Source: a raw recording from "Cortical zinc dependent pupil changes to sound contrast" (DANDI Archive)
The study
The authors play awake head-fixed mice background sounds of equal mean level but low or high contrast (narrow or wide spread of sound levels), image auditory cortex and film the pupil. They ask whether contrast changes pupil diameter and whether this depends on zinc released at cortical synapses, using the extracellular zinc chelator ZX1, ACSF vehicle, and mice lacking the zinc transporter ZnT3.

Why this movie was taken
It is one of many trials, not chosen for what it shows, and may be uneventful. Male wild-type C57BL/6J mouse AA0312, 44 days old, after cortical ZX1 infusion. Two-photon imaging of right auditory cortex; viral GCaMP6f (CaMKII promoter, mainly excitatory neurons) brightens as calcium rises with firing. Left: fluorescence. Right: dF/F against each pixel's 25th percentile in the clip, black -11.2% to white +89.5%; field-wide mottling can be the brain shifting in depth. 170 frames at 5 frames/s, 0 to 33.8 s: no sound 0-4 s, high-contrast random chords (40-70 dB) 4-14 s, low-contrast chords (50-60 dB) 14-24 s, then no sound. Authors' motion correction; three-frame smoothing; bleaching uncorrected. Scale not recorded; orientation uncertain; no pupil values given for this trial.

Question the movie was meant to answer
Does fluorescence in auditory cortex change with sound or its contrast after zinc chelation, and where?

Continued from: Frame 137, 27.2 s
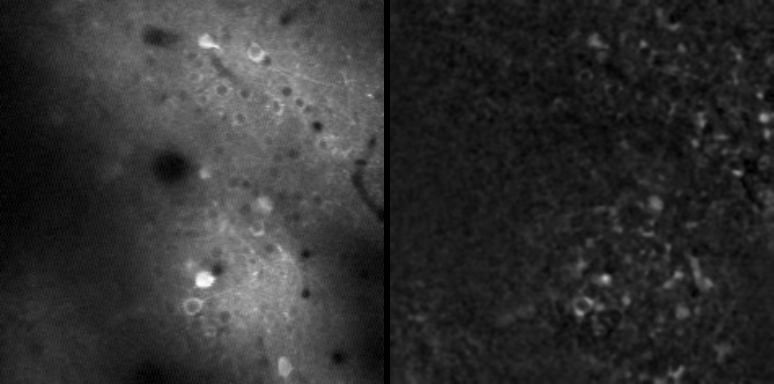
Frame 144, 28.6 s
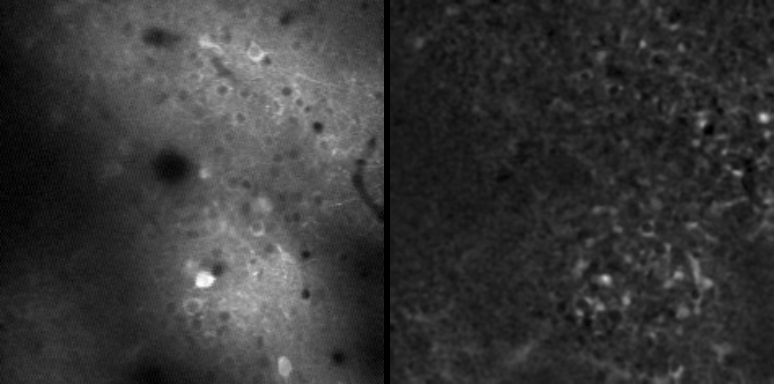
Scattered dendrites light up together about 4 s into the final silence, most simply read as a brief calcium event in one widely branching cell or several co-active ones. A bent process right of the mid-field soma begins to brighten by 27.6 s. By 28.0 s it is joined by short segments around the right-hand vascular track and a long, thin branching process near the large void, and all then fade over about 0.6 s, a pace GCaMP6f decay would allow. The brightest soma and the vessels change little up to the peak, which favours calcium over refocusing. No parent soma is identifiable, so the branches may belong to deeper pyramidal cells.

Drift returns during the decay: a fine strand emerges toward the vascular track by 28.2 s, and the soma beside the upper track narrows to a slender process by 28.6 s, so the fading is not purely calcium clearance. The ring-shaped neuron finishes its transient, and the mid-field soma sinks toward baseline. Coming this late, the event looks spontaneous rather than sound-driven.

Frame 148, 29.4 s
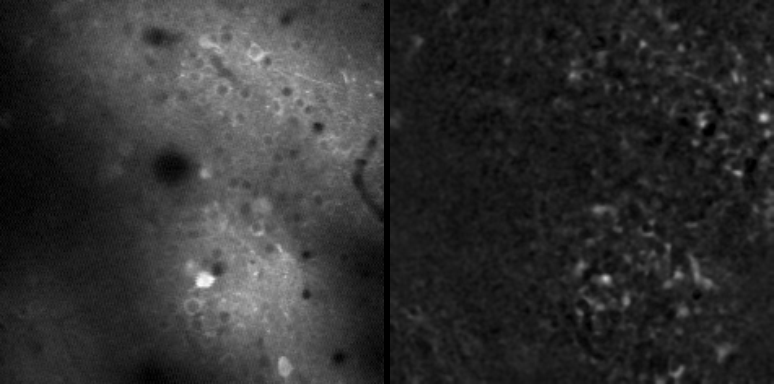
The whole field brightens briefly about 5 s into silence, and a short dendritic event in the upper patch rides on its falling side. Fluorescence climbs about 5% from 27.4 s to a crest at 28.8 s and is back near its former level by 29.4 s, in both labelled patches and the band between them. A burst of shared neuropil activity, perhaps with a change in arousal, would fit. Dark, unlabelled vessels brighten as well, however, so out-of-focus light is involved and a small movement could produce it. With no sound playing, it is not sound-evoked.

A curved process near the upper patch's edge emerges at 28.8 s, is brightest at 29.0-29.2 s, and by 29.4 s keeps only a weak lower stub. A forked segment beside the right-hand vascular track and a compact spot at the field's edge follow a similar course. Because fine texture in the patch changes little, a brief calcium rise in one cell's branches, or in co-active cells, is more likely than refocusing, though the vascular track's upper end darkens and some movement remains possible. The brightest soma barely changes, and the mid-field soma stays low.

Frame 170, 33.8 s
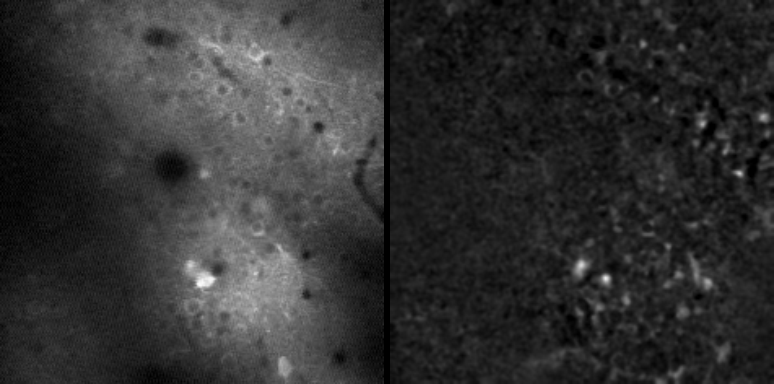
The network ends the silence with sparse, staggered calcium events and no coordinated rise. A short profile in the weakly labelled region appears at 29.6 s, peaks at 29.8-30.0 s and largely fades by 30.8 s, while spots in the upper patch and near the right-hand vascular track brighten briefly around 30.0 s. A prominent upper-patch soma brightens modestly at 31.6 s and dims by 32.4 s. A compact spot with a thin process, perhaps a cell or dendritic branch point, peaks in the far corner at 32.2-32.4 s, and a faint long process near the lower edge emerges at 33.0 s, peaks near 33.4 s and fades.

A soma adjoining the brightest one rises abruptly from 33.0 to 33.2 s, from about 20% to 50% dF/F, dips by 33.6 s and brightens again in the last frame. The first rise, with the brightest soma and texture nearly steady, is probably firing. The second coincides with a small change in tissue texture, so movement may contribute, and the clip ends before it can be followed.

These events come about 6-10 s after sound and look spontaneous. Across this trial, no clear population-wide response to sound or its contrast can be separated from drift; one recording without a vehicle comparison cannot show what zinc chelation did.

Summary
Auditory cortical excitatory neurons integrate thalamic and cortical glutamate against local inhibition, and spiking raises the calcium that GCaMP6f reports. In other work, synaptic zinc raises the gain of these principal neurons, and ZX1 lowers their responses to louder tones (PMC5876454). In silence (0-4 s) one neuron and its dendrites filled with calcium and cleared, and a few small structures followed. During high-contrast chords, the soma beside the upper vascular track climbed from about 4.4 s until it neared the recording's ceiling. A mid-field neuron rose from about 5.6 s to near the display ceiling by 9.2 s, then dimmed from about 12 s. Tissue movement, slight from 13.6 s and large from 14.0 to 15.8 s, obscured the contrast switch. The mid-field neuron rose again by 16.6 s and stayed strong until about 21 s. Branching dendrites lit at 24.0 s and were gone by about 25.5 s. In the final silence both slow somata weakened, a ring-shaped neuron fired at 26.4-27.2 s, and scattered brief events followed. The whole field also brightened by a few percent, slowly to 19-20 s and briefly near 24.0 and 28.8 s.

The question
This movie answers partly, and only for this trial. No population-wide rise followed sound onset (4.0-4.8 s); the field dimmed by about 2%, whereas two other animals' trials, one of them after ZX1, rose nearly 3%. At offset the field brightened by about 3%, cresting at 24.0-24.2 s, but a depth shift coincided and an unprompted swing at 28.8 s was larger, so no offset response is established. The stronger changes were in scattered cells. The upper soma began to rise within about 0.4 s of sound onset and started to fall at offset (24.4 s), the closest match to the sound; the mid-field soma rose late under each contrast. Sound drive, arousal or spontaneous firing could each explain this. The contrast comparison is not answered, because movement at 13.6-15.8 s hides the switch; the dark lower neuropil at 14.8 s mostly recovers as the tissue returns. Without this animal's vehicle or pre-ZX1 trials, no zinc effect can be assigned.

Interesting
First, the upper soma stayed raised through most of the sound and fell after it. This could mean sustained sound drive, state-linked firing or poor calcium handling. I am fairly confident of its rise and fall, less of its course between, because its signal reached the recording's ceiling and depth shifted around both transitions. Repeated and sound-free trials at lower gain, with a red structural label, would test it.

Second, dendrites lit together twice: one neuron's arbor at 0.2-1.4 s, and branches converging on a thick stem at 24.0 s. This suggests back-propagating spikes or a regenerative dendritic event, perhaps in a deeper pyramidal cell for the second. Calcium events are probable; their type is unknown. Sparse labelling with simultaneous soma and dendrite imaging would identify it.

Third, the largest movement surrounded the contrast switch, with a slight part before it and most after it, perhaps self-generated movement, an arousal reaction, or coincidence. The displacement is clear, its cause is not. Aligning pupil, face and locomotion recordings across many switches would test this, and whether the brief field-wide brightenings are arousal-linked neuropil activity or tissue motion.

